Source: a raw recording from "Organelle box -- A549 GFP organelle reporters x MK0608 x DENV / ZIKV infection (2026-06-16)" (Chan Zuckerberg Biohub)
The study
Live human A549 lung adenocarcinoma cells, each well carrying one GFP organelle marker and one mCherry virus reporter, are filmed in 3D with or without dengue or Zika virus, and with MK-0608 (an inhibitor of viral genome replication) or its solvent DMSO.

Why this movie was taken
It is one of 16 fields of well C3, dengue virus plus DMSO, the infected arm without drug; other wells with this marker are uninfected or drug-treated. Top left: GFP-G3BP1, a stress granule marker. Top right: label-free phase, one plane. Bottom left: mCherry pAL40, a dengue infection sensor; from general knowledge, not the record, such sensors sit in the endoplasmic reticulum and move to the nucleus once cut by the viral protease. Bottom right: merge, GFP green, mCherry magenta. Four frames at 0, 6, 12 and 18 h after the first; filming began a few hours after virus was added, dose not given. 0.353 µm per pixel, no printed clock. GFP is a maximum projection that may miss part of the cells' depth; gamma is 0.7 and bright parts can saturate. Bleaching, drift and focus are uncorrected. Cells can move, divide or detach unseen between frames; fields may overlap.

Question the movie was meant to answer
In dengue-exposed cells without drug, do the distributions of G3BP1 and the sensor, or the cells themselves, change over 18 h, and in which cells?

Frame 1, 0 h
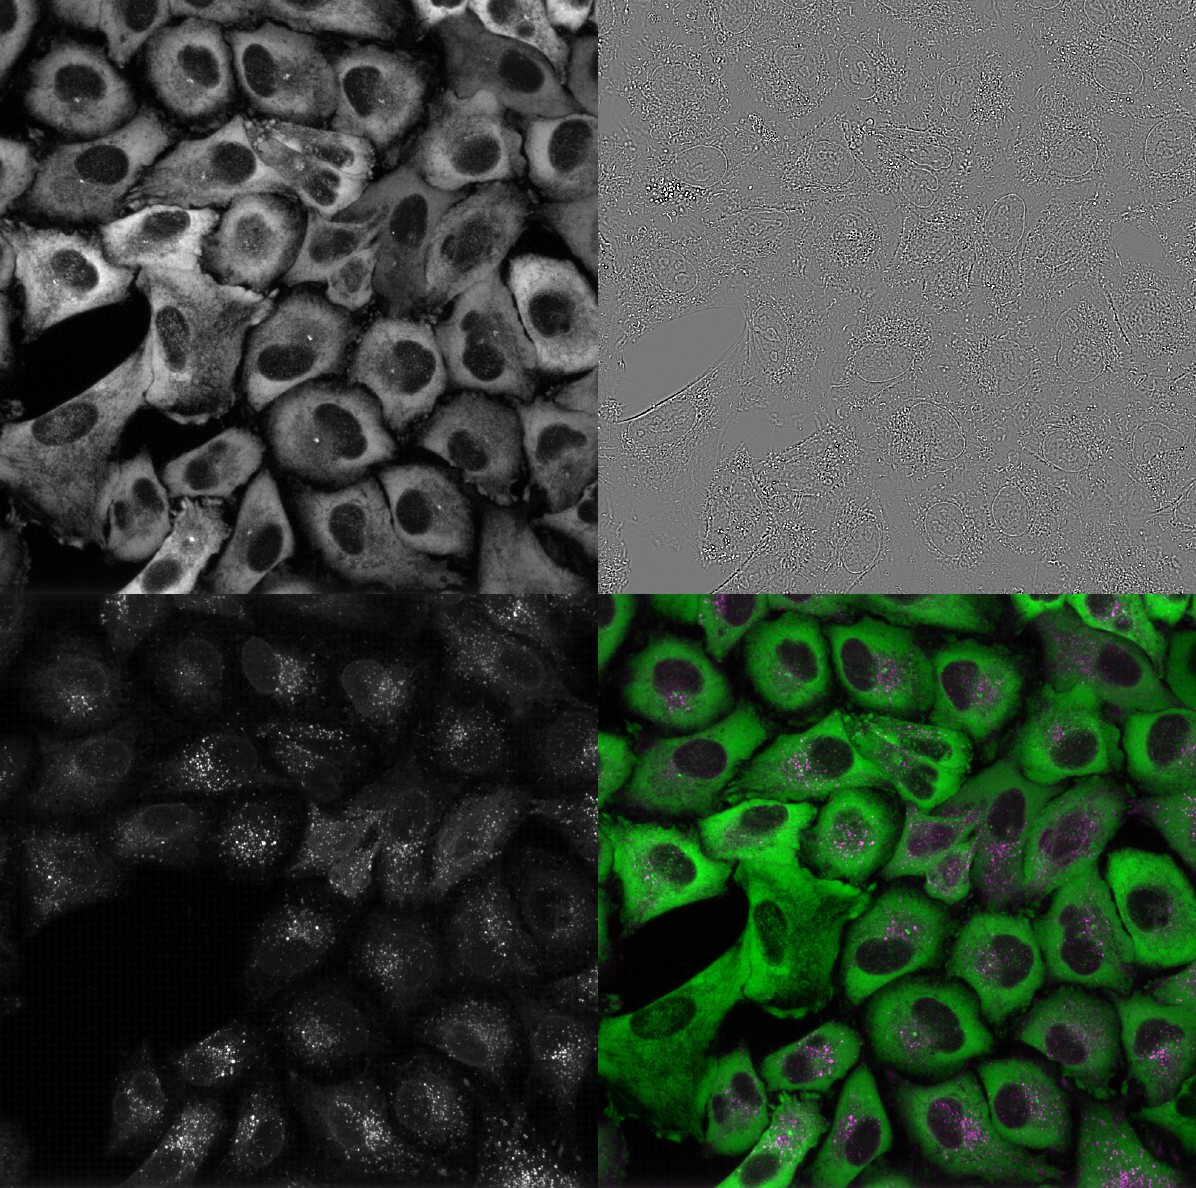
These A549 cells are a host system in which dengue's RNA genome must be translated and copied on remodelled ER membranes. G3BP1 is an RNA-binding protein that normally stays dispersed in the cytosol. When translation initiation stalls and untranslated mRNA accumulates, it condenses with that mRNA into stress granules. In other work, dengue and related flaviviruses often suppress this assembly, so infection need not produce granules. The mCherry sensor asks a separate question: has the viral protease been made? Cleavage should free the reporter from the ER to enter the nucleus.

At this point the cells look largely unstressed. G3BP1 fills the cytoplasm and is mostly excluded from nuclei, with only one or a few small bright foci in some cells rather than the many granules of a full stress response. The sensor is mainly cytoplasmic, in clustered puncta beside the nucleus over a fainter haze; the puncta may be reporter held in lysosomes, since mCherry resists degradation there. A few nuclei show faint signal or a rim, but none is clearly filled, so there is no convincing protease readout yet. The cells are spread and nearly confluent. Two large cells bordering the gap have almost no sensor, so they could be infected without reporting it.

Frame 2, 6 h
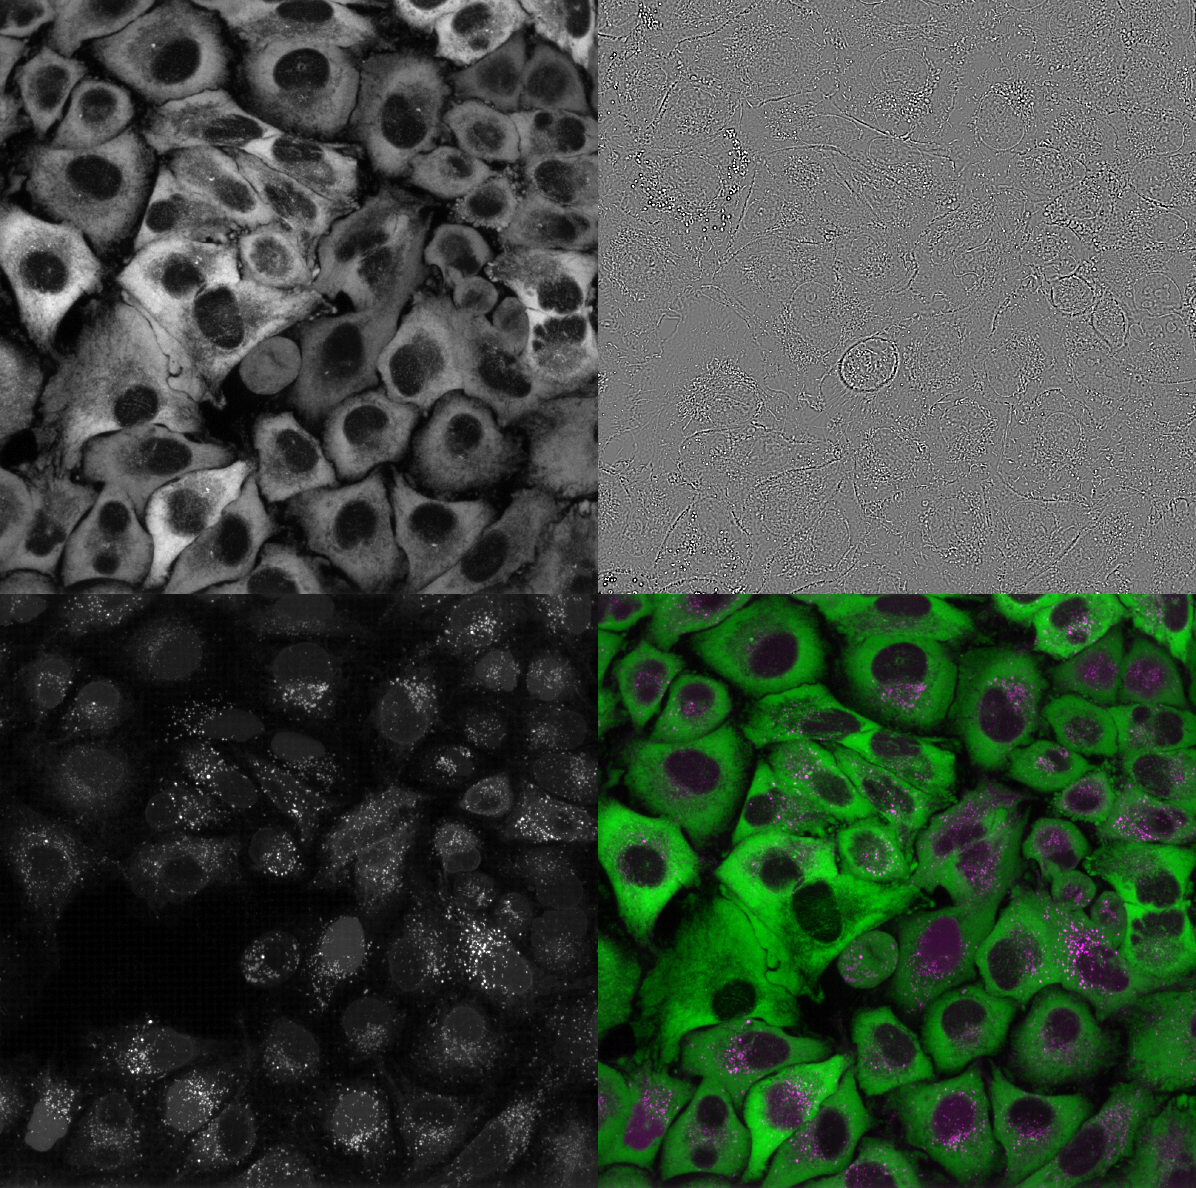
The viral protease has probably become active in a subset of cells, the first sign here that dengue RNA is being translated. The sensor now fills the nucleus strongly in a cell beside the shrinking gap and in another at the field's lower-left edge. In all, about six nuclei are brighter than essentially any in uninfected cells at this time. Many others show a weaker, graded signal, which uninfected nuclei also carry, so no single weak nucleus can be called positive. Yet the typical nucleus-to-cytoplasm ratio here has risen from about 1.2 to 1.6 since the first frame while it stayed near 1 in uninfected fields, so some of the graded signal is probably early cleavage. Perinuclear puncta persist even in the strongly positive cells, as expected if they hold a reporter pool that cleavage does not release.

G3BP1 remains dispersed, with only sparse small foci like those of uninfected cells and no granule burst in the clearest reporter-positive cells. Dengue may be suppressing assembly, or translation may never have stalled enough to trigger it.

The monolayer is still healthy enough to spread into most of the gap, led by large sensor-poor cells whose infection remains unreadable. A rounded cell beside it has G3BP1 throughout except for a faint central band, suggesting mitosis with the nuclear envelope dissolved rather than death.

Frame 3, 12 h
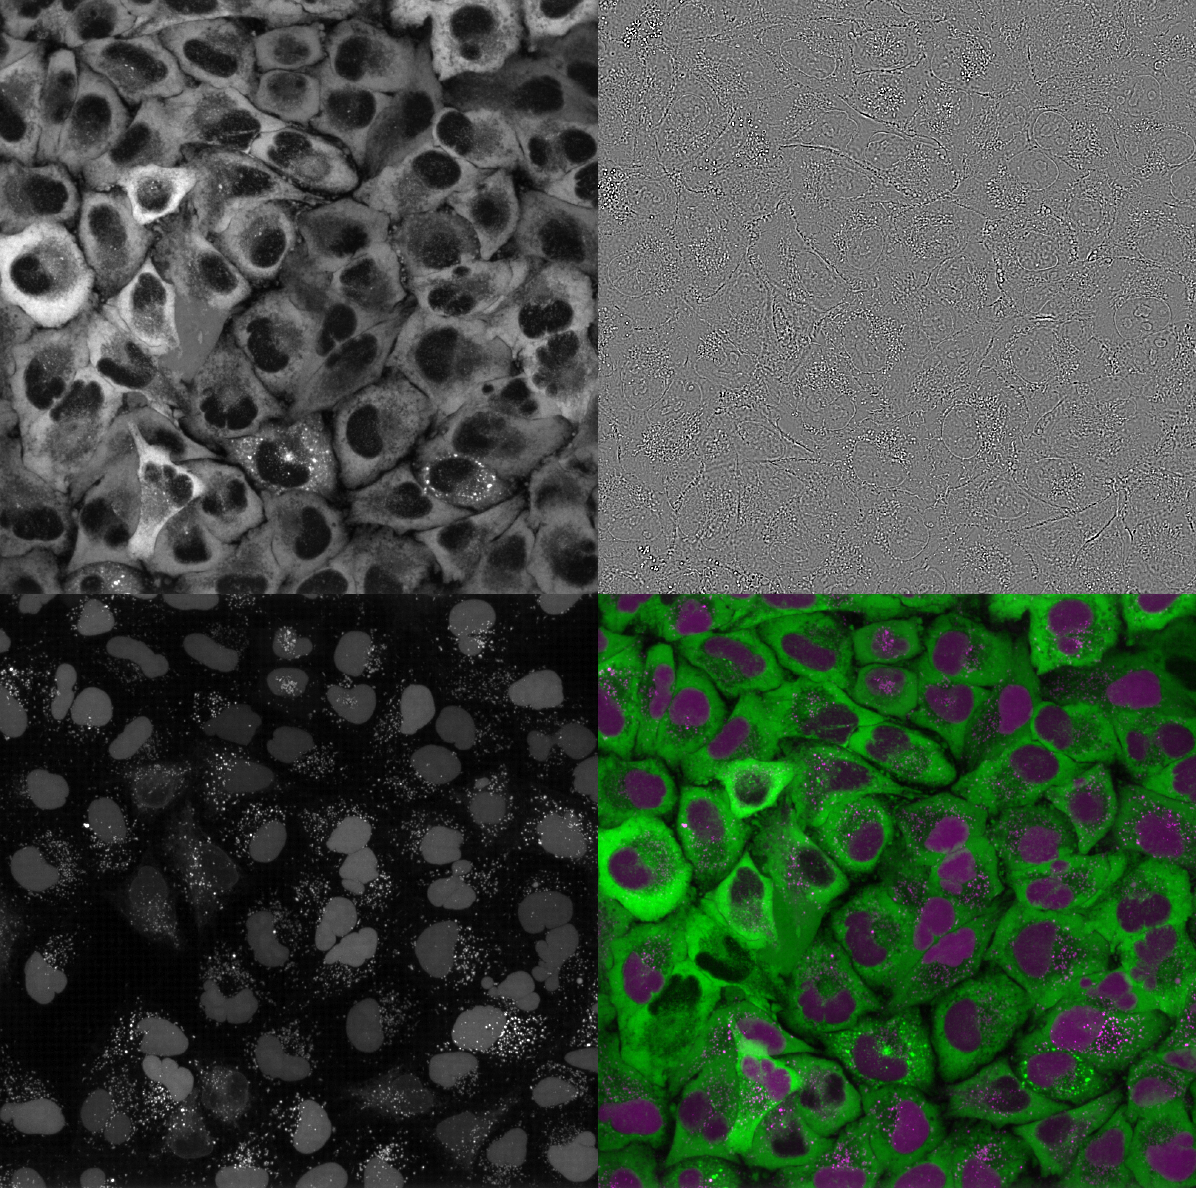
Dengue protease activity has probably spread through most of the monolayer. The sensor now fills about four in five readable nuclei while its cytoplasmic haze has fallen to roughly a third of its 6 h level. That fits cleavage and relocation rather than increased expression alone: in uninfected wells the sensor also brightens with time, but its cytoplasmic haze does not fall and the nuclei do not fill. A minority, including cells near the former gap, keep the sensor cytoplasmic, and some there remain too sensor-poor to read.

Many nuclei are indented or crescent-shaped around a grainy juxtanuclear zone, more than at 6 h. In other work, flaviviruses concentrate remodelled ER into a large perinuclear compartment (PMC10754076), which could press on the nucleus. Uninfected A549 cells here have indented and lobed nuclei just as often, however, so nuclear shape alone is not a sign of infection.

G3BP1 has condensed into many bright granules in about three cells, all with sensor-positive nuclei, suggesting translation has stalled there. Most sensor-positive cells keep G3BP1 dispersed, consistent with suppression that occasionally fails, or with stress that few cells experience; dengue-infected hepatoma cells likewise made only a few sporadic, oscillating granules (PMC5225315). The layer has closed the gap and shows no widespread rounding or loss.

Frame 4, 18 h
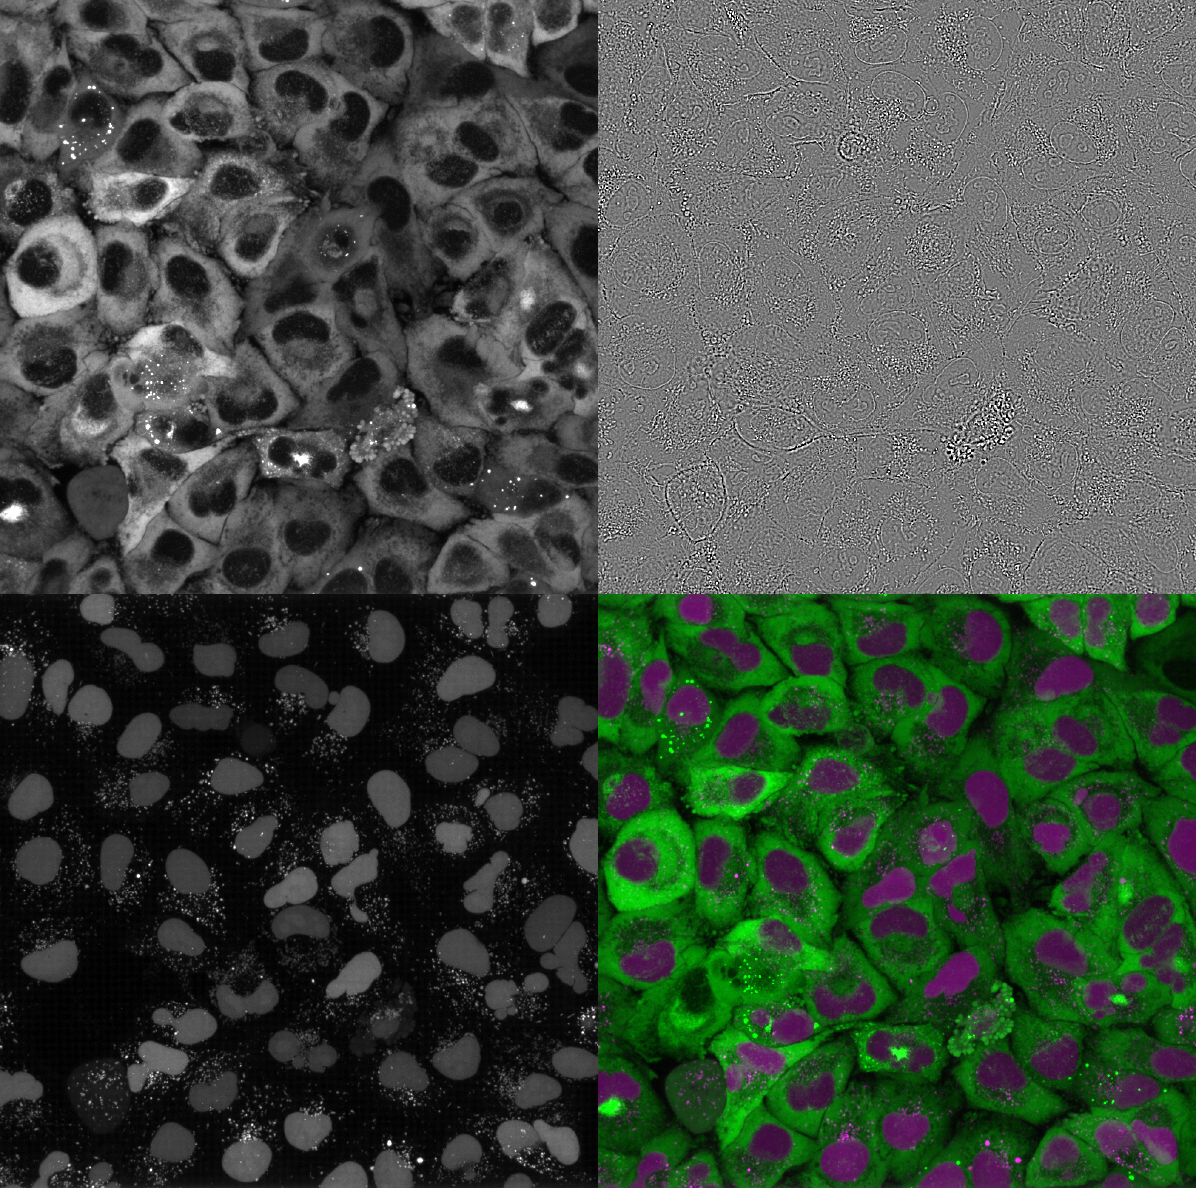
Dengue protease activity now probably reaches nearly every readable cell: almost all nuclei hold sensor, and most cells that kept it cytoplasmic at 12 h have converted or can no longer be identified. A few sensor-poor cells remain unreadable.

G3BP1 condensation is spreading but still involves a minority. Bright foci or masses now appear in roughly a dozen cells, up from about three, and no uninfected field looks like this at the same time. Some cells carry scattered granules, while others carry a large mass beside or between nuclear lobes. These masses could be granules that have gathered together or G3BP1 retained with viral RNA; G3BP1 alone cannot separate them. Several other cells show a rounded, well-bounded zone beside the nucleus where G3BP1 is fainter or forms a rim, a pattern not clear in uninfected cells and perhaps the remodelled ER compartment. Most sensor-positive cells still keep G3BP1 out of granules, so protease activity is not sufficient for condensation.

One cell is now shrunken and covered in blebs, probably apoptotic, though the cause is unproven. A smooth, rounded cell elsewhere has G3BP1 and sensor throughout with no nuclear boundary, more consistent with mitosis. The layer otherwise remains intact, so widespread infection signs precede widespread death.

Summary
Dengue translates its genome on ER membranes, producing a protease that should cut the sensor free to enter the nucleus. G3BP1 reports a different host response: it condenses with untranslated mRNA when translation initiation stalls. At 0 h, G3BP1 was dispersed apart from sparse foci also seen in uninfected cells, and the sensor was mainly cytoplasmic. By 6 h, about six nuclei, two of them strongly filled, were brighter than essentially any uninfected nucleus, and many others had a weak, graded signal, while G3BP1 stayed dispersed. By 12 h, about four in five readable nuclei were filled and the cytoplasmic haze had fallen to roughly a third, probably because viral protease was active in most cells; about three cells carried many G3BP1 granules. By 18 h, nearly every readable nucleus was positive, roughly a dozen cells had G3BP1 granules or large masses, and several others had a rounded, G3BP1-contrasted zone beside the nucleus. The monolayer had closed its gap by 12 h and remained largely intact, although one cell was blebbing and probably dying at 18 h.

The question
Largely answered for the sensor, partly for G3BP1. The sensor moves from cytoplasm to nucleus in a few cells at 6 h, most at 12 h and nearly all readable cells at 18 h. Two uninfected DMSO fields and one uninfected drug-treated field show no such shift, so it depends on the virus being added. In one infected field with MK-0608 the shift still occurs but later, mostly between 12 and 18 h, so the drug appears to delay rather than abolish it. G3BP1 condenses in only a minority, at 12 and 18 h; the clear cases at 12 h have sensor-positive nuclei, and most positive cells keep it dispersed. Comparable granule-filled cells were not seen in the uninfected fields, but a few appeared at 18 h in the infected, drug-treated field. Indented nuclei are as common in uninfected cells and do not mark infection. There is little death. These are single wells per condition, six-hour gaps prevent reliable tracking, and sensor-poor cells cannot be scored.

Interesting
1. Most cells convert between 6 and 12 h, without an obvious expanding focus. They were probably infected by the original inoculum, since a full dengue cycle usually takes longer than this interval. The later shift under MK-0608 suggests that genome copying speeds protease build-up. Confidence is moderate. Blocking secondary entry with neutralising antibody after adsorption, with frequent imaging and a range of drug doses, would test this.

2. At 18 h some cells have large juxtanuclear G3BP1 masses and others a rounded zone beside the nucleus. The zone may be the perinuclear compartment into which flaviviruses concentrate ER (PMC10754076), and the masses may be gathered granules or G3BP1 retained with viral RNA. The structures are clear, but their identity is a guess. Staining for double-stranded RNA, NS3, eIF3 and poly(A) RNA would separate these. Nocodazole would test whether the masses need microtubules; convergence of the ER compartment did not in other work (PMC10754076).

3. G3BP1 condenses in only some sensor-positive cells. They may have more viral RNA, stronger PKR signalling or later-stage infection, or granules may come and go, as in dengue-infected hepatoma cells (PMC5225315). In other work, eIF2α phosphorylation in dengue infection needs PKR and peaks at 24 h (PMC10653888). The variation is clear, but its explanation is a guess. Tracking single cells at short intervals, then measuring viral RNA, phospho-eIF2α and puromycin incorporation, with PKR knockout, would test it.

